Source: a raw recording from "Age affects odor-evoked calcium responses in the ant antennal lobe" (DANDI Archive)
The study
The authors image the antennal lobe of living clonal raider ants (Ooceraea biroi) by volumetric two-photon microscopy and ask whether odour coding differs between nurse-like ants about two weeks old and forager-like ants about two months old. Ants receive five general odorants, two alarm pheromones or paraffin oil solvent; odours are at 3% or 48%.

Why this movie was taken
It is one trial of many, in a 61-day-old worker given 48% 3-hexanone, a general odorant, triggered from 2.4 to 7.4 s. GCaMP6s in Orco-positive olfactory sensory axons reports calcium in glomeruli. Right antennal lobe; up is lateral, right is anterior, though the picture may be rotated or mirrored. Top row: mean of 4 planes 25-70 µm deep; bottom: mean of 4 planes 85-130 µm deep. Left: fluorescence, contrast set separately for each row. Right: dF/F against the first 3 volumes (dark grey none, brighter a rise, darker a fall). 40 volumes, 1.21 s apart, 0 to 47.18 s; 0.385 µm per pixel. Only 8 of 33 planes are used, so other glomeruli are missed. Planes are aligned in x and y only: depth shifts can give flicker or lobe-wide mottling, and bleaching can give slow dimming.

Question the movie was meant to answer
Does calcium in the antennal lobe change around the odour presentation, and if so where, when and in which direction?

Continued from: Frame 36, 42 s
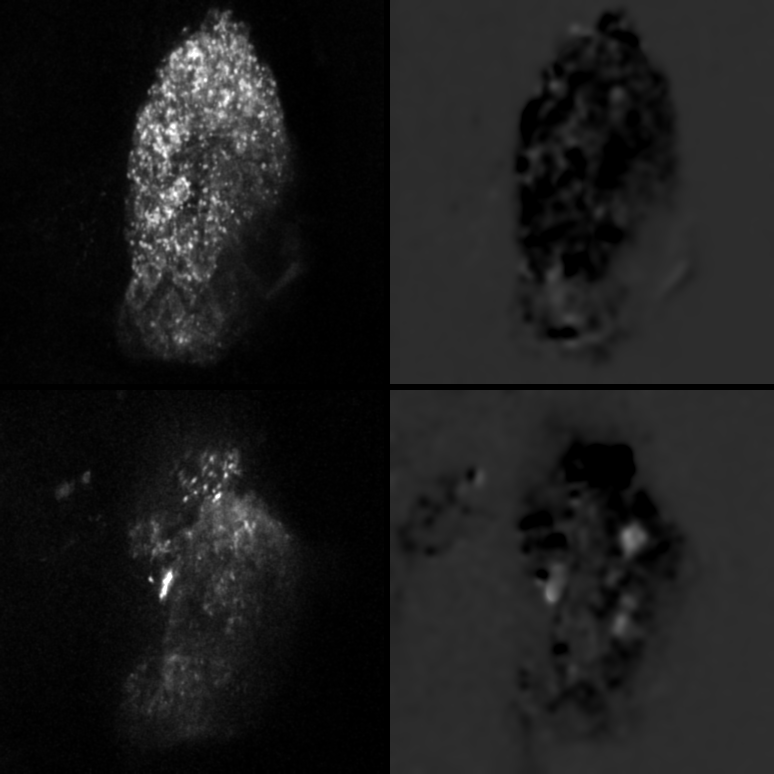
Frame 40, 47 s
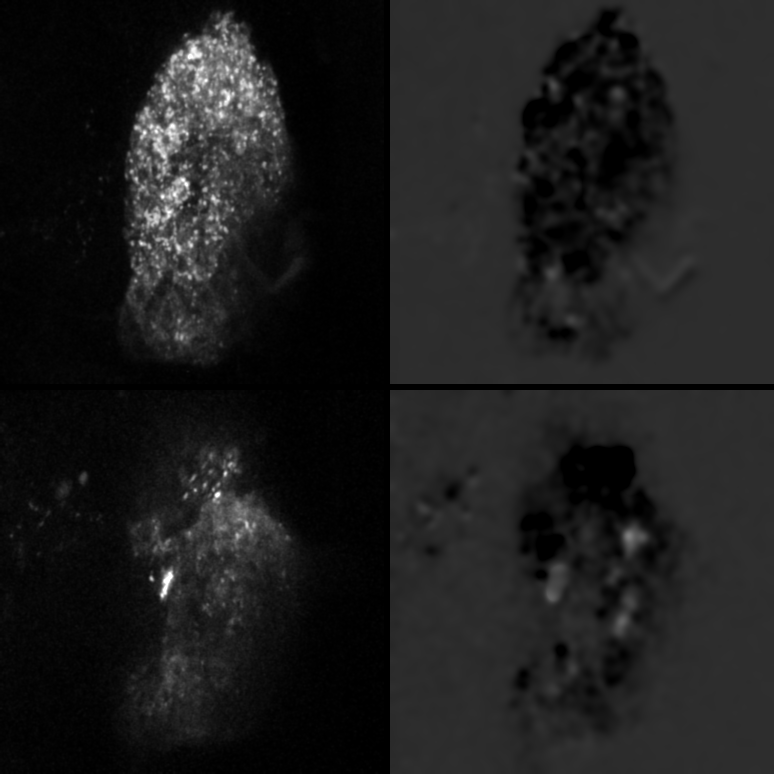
The sensory axons of the main glomerulus lose only a little more calcium and have not fully returned to rest when the recording ends, almost 40 s after the odour command. Its dF/F eases to about +20%, a tenth of the peak, and the patch turns from compact to angular by 45 s. The medial glomerulus stays level at roughly +15%, so the two have nearly converged. Both remain above the surrounding interior, which has slipped below baseline.

The lateral cluster stays uniformly dark throughout, so the tissue is probably still displaced, and some remaining signal or loss in both glomeruli could be residual misalignment. The shallow darkening eases slightly after 44 s, which bleaching alone would not do. The posterior-edge oval keeps the elongated shape of the bright resting structure and dims, still favouring movement.

Overall, 3-hexanone drove an excitatory and unusually long input: one strong deep glomerulus, a weaker second, and a broader set of weakly activated inputs across the deep interior and probably the shallow medial lobe, which faded first. Suppression is not convincing in these planes.

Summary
Olfactory sensory neurons carry odour information from the antenna to the antennal lobe, where axons sharing a receptor generally converge on one glomerulus. When an odorant opens receptor–Orco channels, spikes bring calcium into those terminals, and GCaMP6s reports it. The lobe was near rest at 0 s. By about 5 s, 2.4 s after the trigger, sensory axons in one deep anterior glomerulus, or a few neighbours, gained calcium strongly. A weaker medial glomerulus followed, and by 8 s many deep interior places, with some in the shallow medial lobe, rose weakly. The main signal peaked near +225% at 10 to 12 s, after the odour command ended, then declined slowly throughout: half its peak by about 24 s, a tenth at 47 s. The medial one peaked near +70%, held to about 22 s and then fell. The weaker rises faded first, mostly gone by 27 s. Prolonged firing or slow calcium clearance probably sustained the signals. The lateral cluster's repeated darkening and recovery best fits dense axons moving out of and into the sampled planes.

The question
Yes, for where, when and direction within these planes: calcium rises after odour onset. The main anterior glomerulus is convincing: absent at 0 and 3.6 s, clear at 5 s, about +210% at 8 s, +140% at 19 s, +100% at 30 s and +20% at 47 s. The medial glomerulus is also convincing, because it rises in place here and again in another 48% 3-hexanone trial of the same ant. The weaker deep rises are probably mostly real too: their pattern at 6 to 13 s closely matches the early response in that other trial, and this ant's 48% ethanol trial shows no such pattern. Weak shallow medial responses are likely for the same reason, though movement mottling blurs them. Suppression is not shown: the lateral cluster is dark at 8 s, mixed at 19 s, near baseline at 30 s and dark again at 47 s, as movement predicts. The late oval at the posterior edge has a counterpart in the ethanol trial and is probably movement. Most planes are unseen and no solvent trial was compared, so this is not the full response map.

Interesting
1. Calcium in the main glomerulus outlasts the odour command by almost 40 s, and it is similarly long-lived in this ant's other 3-hexanone trial. The rise is real, but the cause of its length is unknown: lingering odorant, firing after odour loss, or slow calcium clearance. In flies, most glomerular sensory-axon responses fall rapidly after odour offset and reach baseline within a 20 s recording (PMC5960692). Measuring odour at the antenna, recording sensory spikes and giving shorter or 3% pulses would separate the causes.

2. The same ant, odour and nominal dose gave a much larger and broader response in the other trial, recruiting nearly the whole deep interior. The two trials begin in the same glomeruli, so the order of recruitment may reflect receptor affinity while its extent reflects how much odour arrived or how responsive the neurons were. I am confident of the difference but not of its cause. Measured odour concentration, randomised repeats and a dose series would test it.

3. Tissue movement peaks at 7 s, during the odour command. It could be a motor response to odour or airflow, but neither the other 3-hexanone trial nor the ethanol trial of this ant shows such a burst then, and smaller shifts recur later, so I have low confidence in a link. Solvent and no-stimulus trials, with antennal or muscle recording and a calcium-insensitive axon marker, would show whether odour triggers it.

